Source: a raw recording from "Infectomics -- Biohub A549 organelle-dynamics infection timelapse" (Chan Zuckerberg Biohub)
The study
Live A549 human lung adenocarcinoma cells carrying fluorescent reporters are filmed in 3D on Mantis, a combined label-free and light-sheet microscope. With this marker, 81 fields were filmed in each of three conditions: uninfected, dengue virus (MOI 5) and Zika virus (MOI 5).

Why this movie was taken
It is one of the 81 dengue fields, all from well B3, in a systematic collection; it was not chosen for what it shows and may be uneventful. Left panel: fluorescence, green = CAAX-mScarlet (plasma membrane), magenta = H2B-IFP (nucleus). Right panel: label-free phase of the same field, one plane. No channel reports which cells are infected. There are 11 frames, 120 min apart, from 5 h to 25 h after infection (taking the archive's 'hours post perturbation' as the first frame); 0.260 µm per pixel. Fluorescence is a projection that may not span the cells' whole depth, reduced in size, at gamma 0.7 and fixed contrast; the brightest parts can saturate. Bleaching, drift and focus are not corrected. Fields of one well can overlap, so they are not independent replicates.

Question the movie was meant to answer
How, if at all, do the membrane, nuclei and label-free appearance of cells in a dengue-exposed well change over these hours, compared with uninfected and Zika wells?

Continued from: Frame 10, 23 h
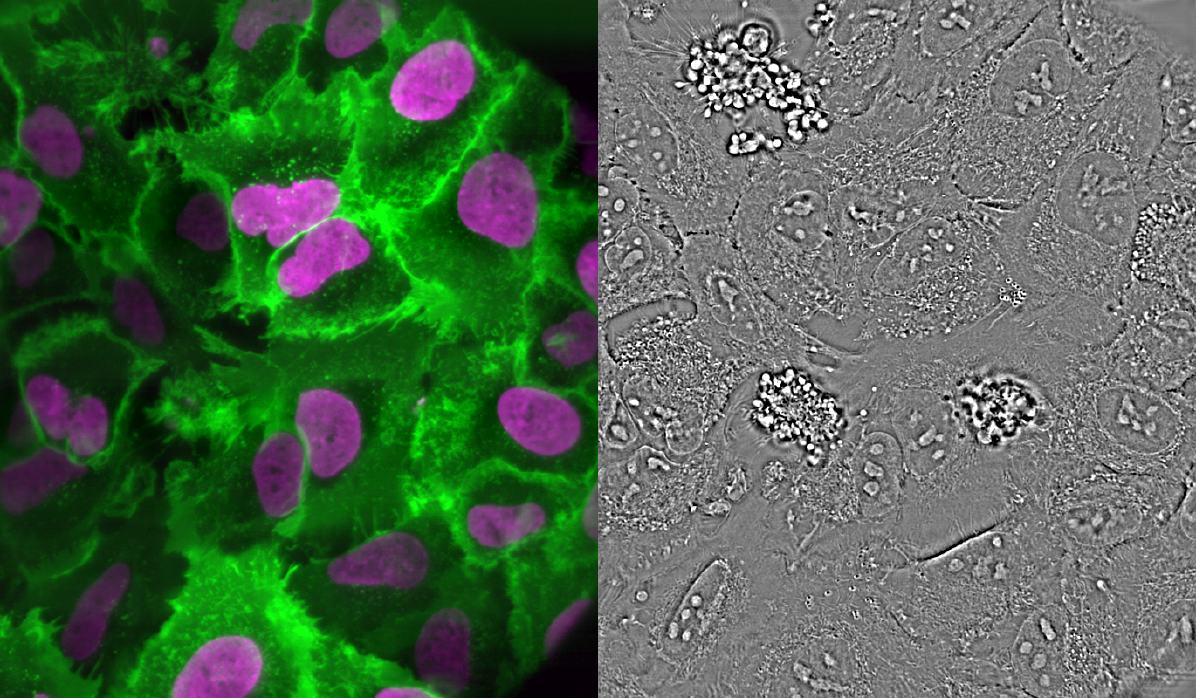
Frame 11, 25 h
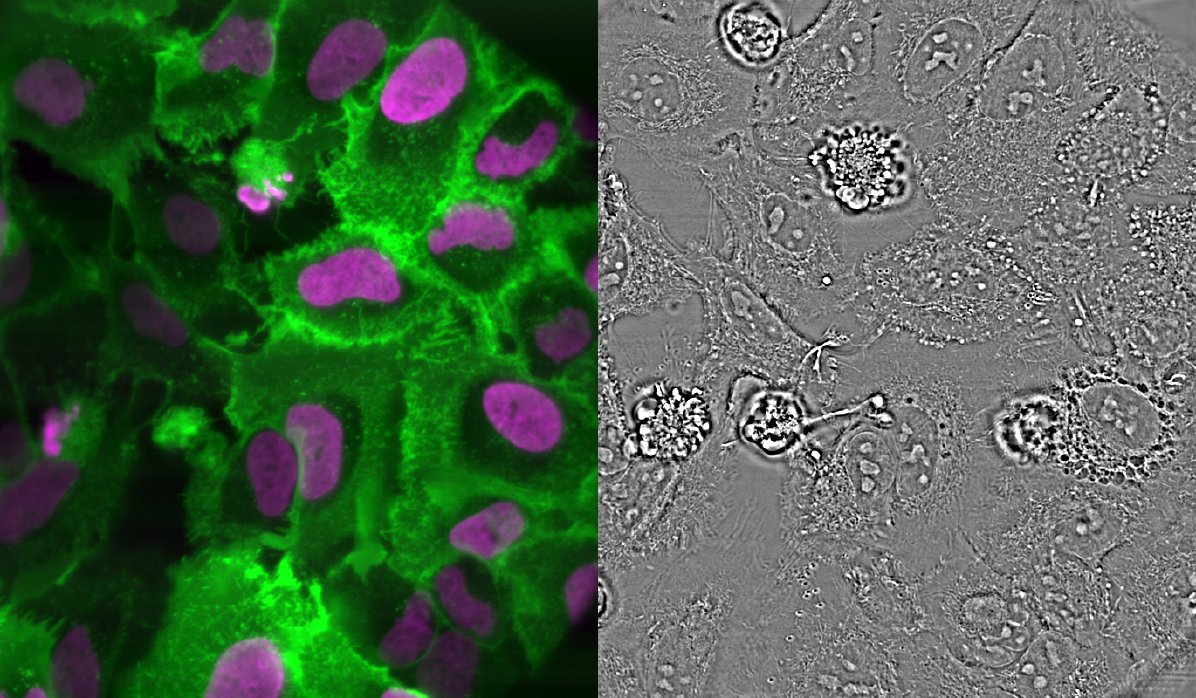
Death in the sheet continues at the pace of the last interval: two more cells have probably undergone apoptosis, making about five since 17 h. One was probably the upper of the two H2B-brightest cells. Bright, condensed H2B fragments now sit under a blebbed, CAAX-positive remnant near its former place, while its partner remains spread. At the left, the cell with the bilobed nucleus has become a refractile cluster with condensed H2B. The left-of-centre corpse has compacted into a ball, and neighbours have left bare gaps on that side, so sealing now lags behind loss.

Survivors still proliferate. The large nucleus right of the bright pair has given way to two smaller, indented ones that together carry the same H2B, and the teardrop nucleus to a matched pair, so two divisions are well supported.

The cell beside the oldest remnant is now packed around its intact nucleus with vesicles 1 to 3 µm wide, absent at 23 h. Their interiors are phase-dark, whereas dense nucleoli are bright, so fluid-filled vacuoles are likelier than lipid droplets or corpse fragments. In Zika-infected cells, ER-derived vacuolation can precede a paraptosis-like death (PMC9555206). Late clustering of deaths favours a dengue effect, but without an infection marker it remains unproven.

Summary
A549 cells maintain an adherent sheet by crawling, spreading into gaps and replacing lost neighbours through division. From 5 to 15 h the dengue-exposed sheet did this without visible collapse: cells closed an oval gap by 9 h, and paired daughters at 11 h had respread by 13 h. Mitosis always fell between frames, but respreading, and H2B shared between paired nuclei, support divisions throughout, including two at 25 h.

The balance then shifted. One cell probably died by apoptosis by 17 h, contracting, blebbing and fragmenting its nucleus, and by 19 h its neighbours were continuous beneath the corpse. Two more cells had collapsed by 23 h and two more by 25 h, about five in all, each from a spread state within one 2 h interval. Bare substrate opened at the left because loss outpaced resealing, while survivors elsewhere stayed spread and kept dividing. Replication followed by host-triggered apoptosis could explain the late timing, but infection was never observed.

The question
The question is answered in part. From 5 to 15 h, membrane, nuclei and phase texture changed in ways that migration, crowding and division explain; early dimming of H2B also occurred in uninfected fields, so it is probably bleaching. From 17 h, and mainly at 23 and 25 h, dying cells lost their spread membrane, their H2B condensed, fragmented or faded, and they became refractile blebbed bodies; one survivor became vacuolated.

Strongly refractile material, mostly corpses here, covered no more than 0.5% of the phase image at 15 h in every field compared. By 25 h it covered about 7% here (including the vacuolated cell), 6% in one Zika field and 1.6% in a second, sparser dengue field, against 0.2 to 0.7% in three uninfected fields, which kept dividing without clustered deaths. This makes imaging damage or ordinary background death a less likely sole cause and suggests a late effect shared by both viruses. It is not proof: there is one well per condition, few fields, uneven density and no infection marker, and other A549 work found dengue-induced death prominent only at 48 h (PMC3817122).

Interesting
1. The cell beside the oldest corpse filled with vesicles around an intact nucleus by 25 h, having lacked them at 23 h. Phase-dark interiors suggest fluid-filled vacuoles, not lipid droplets or debris. Similar foamy cells appeared in the second dengue field at 23 and 25 h, and I saw none in the three uninfected fields. Zika causes ER-derived vacuolation in other cells (PMC9555206), so a virus effect is plausible but uncertain. ER and lysosome markers with viral-antigen (NS3 or E) staining would test it.

2. The upper H2B-bright nucleus was budded early, smoother at 13 to 17 h, deeply notched at 19 h and partly recovered at 21 h; its cell had probably died by 25 h. A weak envelope might predispose to death, or high reporter expression might stress the cell. With one cell, my confidence is low. Lamin staining and tracking nuclear shape against survival across all fields would test it.

3. Neighbours sealed the first death by 19 h but left gaps around later ones. Clustered loss may exceed the sheet's capacity, or infection may impair migration. The gaps are clear, the cause is not. Laser-killing single or clustered cells in infected and uninfected sheets would distinguish them.

